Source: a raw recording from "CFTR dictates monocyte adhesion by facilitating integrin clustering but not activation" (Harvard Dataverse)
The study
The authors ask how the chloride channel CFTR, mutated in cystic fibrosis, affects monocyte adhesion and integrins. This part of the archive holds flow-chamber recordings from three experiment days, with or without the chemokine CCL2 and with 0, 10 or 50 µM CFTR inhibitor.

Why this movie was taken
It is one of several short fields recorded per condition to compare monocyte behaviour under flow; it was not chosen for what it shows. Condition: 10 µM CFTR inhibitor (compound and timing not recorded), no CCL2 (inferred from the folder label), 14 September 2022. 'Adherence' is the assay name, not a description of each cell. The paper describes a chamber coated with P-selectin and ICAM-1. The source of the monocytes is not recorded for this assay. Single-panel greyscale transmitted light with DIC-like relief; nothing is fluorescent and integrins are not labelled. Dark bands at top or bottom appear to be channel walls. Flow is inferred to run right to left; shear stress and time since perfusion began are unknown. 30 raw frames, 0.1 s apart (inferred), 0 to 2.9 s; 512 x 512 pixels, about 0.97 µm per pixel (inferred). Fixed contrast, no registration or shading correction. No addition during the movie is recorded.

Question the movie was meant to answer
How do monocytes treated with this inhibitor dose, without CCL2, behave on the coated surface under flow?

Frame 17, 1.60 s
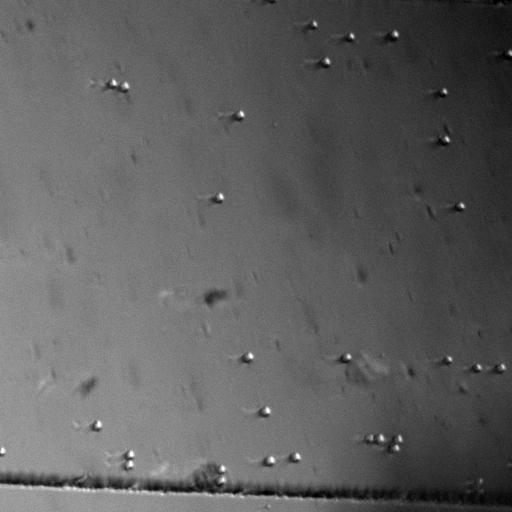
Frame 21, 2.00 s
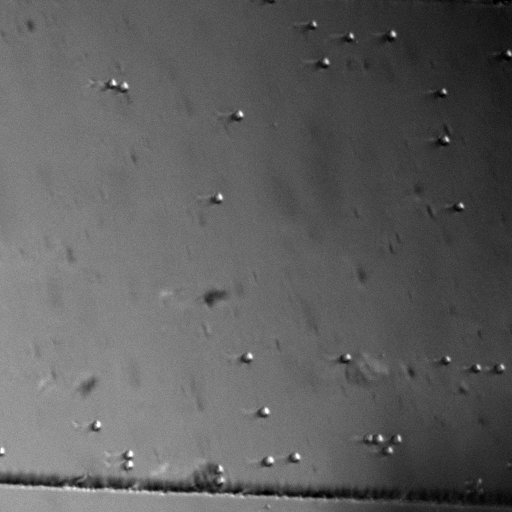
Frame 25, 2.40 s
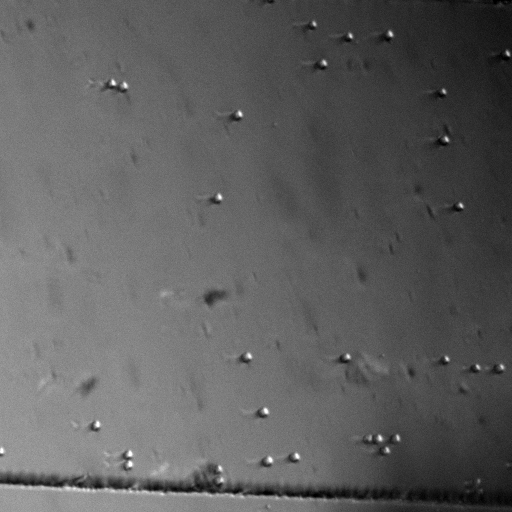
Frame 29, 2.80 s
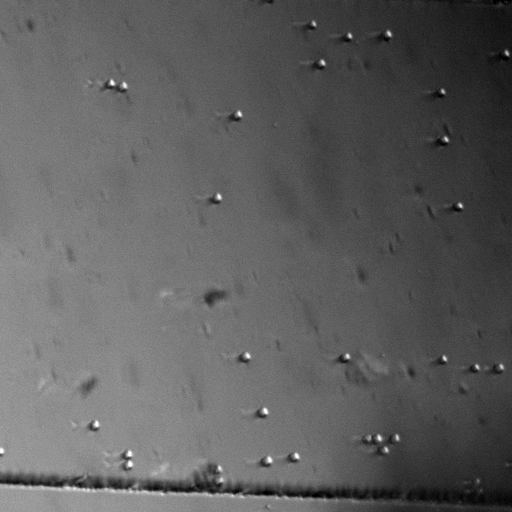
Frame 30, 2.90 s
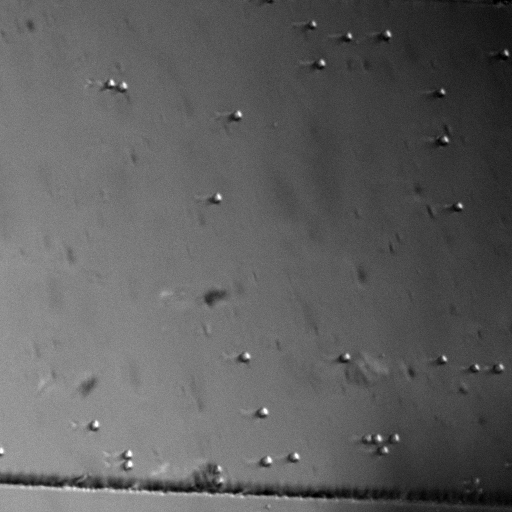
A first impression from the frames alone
One monocyte loses hold in stages, swings round its neighbour and is rebraked beside its companions. Frames: from 1.6 s this cell leaves the shared pace, makes its largest steps between 1.8 and 2.0 s (about 23 µm/s in the notes), shifts about 2 µm toward the wall, then slows to roughly 3 µm/s by 2.8 s. Known: fast-turnover selectin bonds can fail one after another and re-form. Inference: sequential loss of off-centre bonds would give both the gathering speed and the sideways swing. The cell ends just to the wall side of the leading pair, so flow around those cells or brief contact may have helped brake it, not only new floor bonds.

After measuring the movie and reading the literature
One rolling monocyte slips sideways and slows again
One of 27 tracked monocytes, creeping along in contact with another, suddenly slipped about 9 µm beyond its earlier pace, moved 2.6 µm sideways and slowed again; forward jumps as fast were seen in four cells without a touching neighbour, so the forward jump needs no neighbour, while the cause of its sideways move is untested.

What is untested comes first. No movie with a blocked or uncoated floor is available, nothing is labelled and ten frames a second is too slow to resolve bond failures. The cause of this slip therefore cannot be shown here.

What is seen is one event, in 1 of 27 tracked cells. A monocyte crept for 1.6 s in contact with another, their spacing fixed at 9.67 px with a scatter under 0.1 px. It then took steps of 0.80, 0.90, 2.69 and 2.12 px, shifted 2.6 px toward the wall and slowed over several frames. Debris stayed still, and these are raw frames without averaging, so drift or processing did not produce it; only frame 20 is smeared by motion. Two of 26 other cells, far away, also took large steps around then, but such steps occur at similar numbers at other times.

Two parts of the first reading need narrowing. The cell pivots round its neighbour for only 0.1-0.2 s before they part. And it brakes with 4-5 px of free space ahead of it, not in visible contact with the leading pair.

The forward jump is ordinary. All five other movies contain forward jumps, and four cells that look isolated by eye jumped at least as fast. Slowing did not differ between jumps with a tracked cell downstream (40) and without (38; p = 0.28), although the tracker missed some neighbours and most events come from two fields. Jumps when a load-bearing tether breaks are published for rolling neutrophils, including a very large one after several breaks. That is the likeliest explanation of the forward slip; tethers are inferred.

The sideways move is less clear. Sixteen jumps by cells with no touching neighbour shifted at most 1.39 px sideways, less than this cell's 2.6 px. Most larger sideways shifts elsewhere were by cells close to another cell, usually steering round one in front (judged by eye). Here the companion was beside and slightly upstream, so that is not the same geometry. Release from the companion, by a link or plain contact, could explain the move. Against a link: the two cells' steps were not specially correlated, the companion's drift began before they parted, and jumps beside a touching neighbour went away from it in only 13 of 21 cases (p = 0.38).

The source paper could not be opened; its record and abstract do not mention such an event. What is left as new is one sideways shift of unknown cause. The finding is mainly a well-measured example of a known behaviour and scores low.

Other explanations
1. Release from the touching cell C, by a cell-cell link or by contact, caused the sideways move and perhaps the slip (about 35% for the sideways part). For: fixed contact distance for 17 frames, brief roll round C, then separation; of 8 jumps in other movies with a sideways shift of at least 2.4 px, about 6 were by cells beside or touching another cell (by eye). Against: most of those were steering round a cell in front, whereas C was beside and slightly upstream of B; C and B were already drifting sideways together before the release (about 0.5 px), so C's later 1.1 px move is not clearly recoil; jumps beside a lateral touching neighbour went away from it in only 13 of 21, p = 0.38, B excluded. A passive contact would look the same as a bond.

2. Leading cells A and D helped brake B (about 10%). Against: gap of several px during braking, and no difference with a tracked downstream cell (40) or without (38): residual ratio 0.19 vs 0.24, p = 0.28, B excluded. This test is weak: the tracker missed some neighbours (a check and 35 images), and events in one field are not independent.

3. Flow pulse or drift (<2%): debris and field median steady, though two distant cells also stepped.

4. Collision with a passing cell (<5%): nothing in difference images of frames 15-23; a fast or out-of-focus cell could be missed.

5. Identity swap (<1%): continuous, all four cells visible.

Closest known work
Nearest opened: PMC4928115 (passages). Mouse neutrophils rolling on P-selectin: a tether break is followed by a forward microjump; several breaks within about 0.5 s gave a very large jump. Same: forward jump, then slowing. Differs: mouse neutrophils, labelled tethers, known shear; no sideways move or parting from a neighbour in the passages read. Left as new: only the 2.6 px sideways move at separation, in one cell.
PMC8230032 (opened at passages): review; tether breakage gives jumps of about 2 µm, load shifts to the remaining tethers, motion is jerky.
PMC3656870 (opened at passages): THP-1 monocytic cells on VCAM-1 by AFM, with a model in which tether number sets the speed of a tethered cell; no neighbour.
PMC3110418 (opened at passages): HL60 cells deflected sideways along edges of printed P-selectin lines; sideways motion there is set by the pattern, not a neighbour.
PMC8280113 (opened at passages): tethers and slings of leukemic cells on E-selectin; no matching event in the passages.
PMC13685610 (opened at passages): actin cortex and integrin clustering; no slip event in the passages.

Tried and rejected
Neighbour-assisted braking: no difference, 40 vs 38. Sideways motion always away from a touching lateral neighbour: 13 of 21, not significant (14 of 22 with B). Shared B-C steps before the slip: C is not among B's eight best-correlated cells (B-A 0.51, distant cells up to 0.58), which goes against a shared-load link. Other touching pair: stayed together. 'No tracked neighbour within 18 px' as proof of isolation: rejected after viewing; 4 of 20 such cells had a touching, very near or doubtful object, including the two with the largest sideways shifts. 'Nothing else sped up': withdrawn. Lower jump frequency in the three inhibitor fields than the others: one day, confounded by density and time, no claim. The first multi-movie run gave no output, and the next one included wall texture as false tracks; a check limited position and track quality.

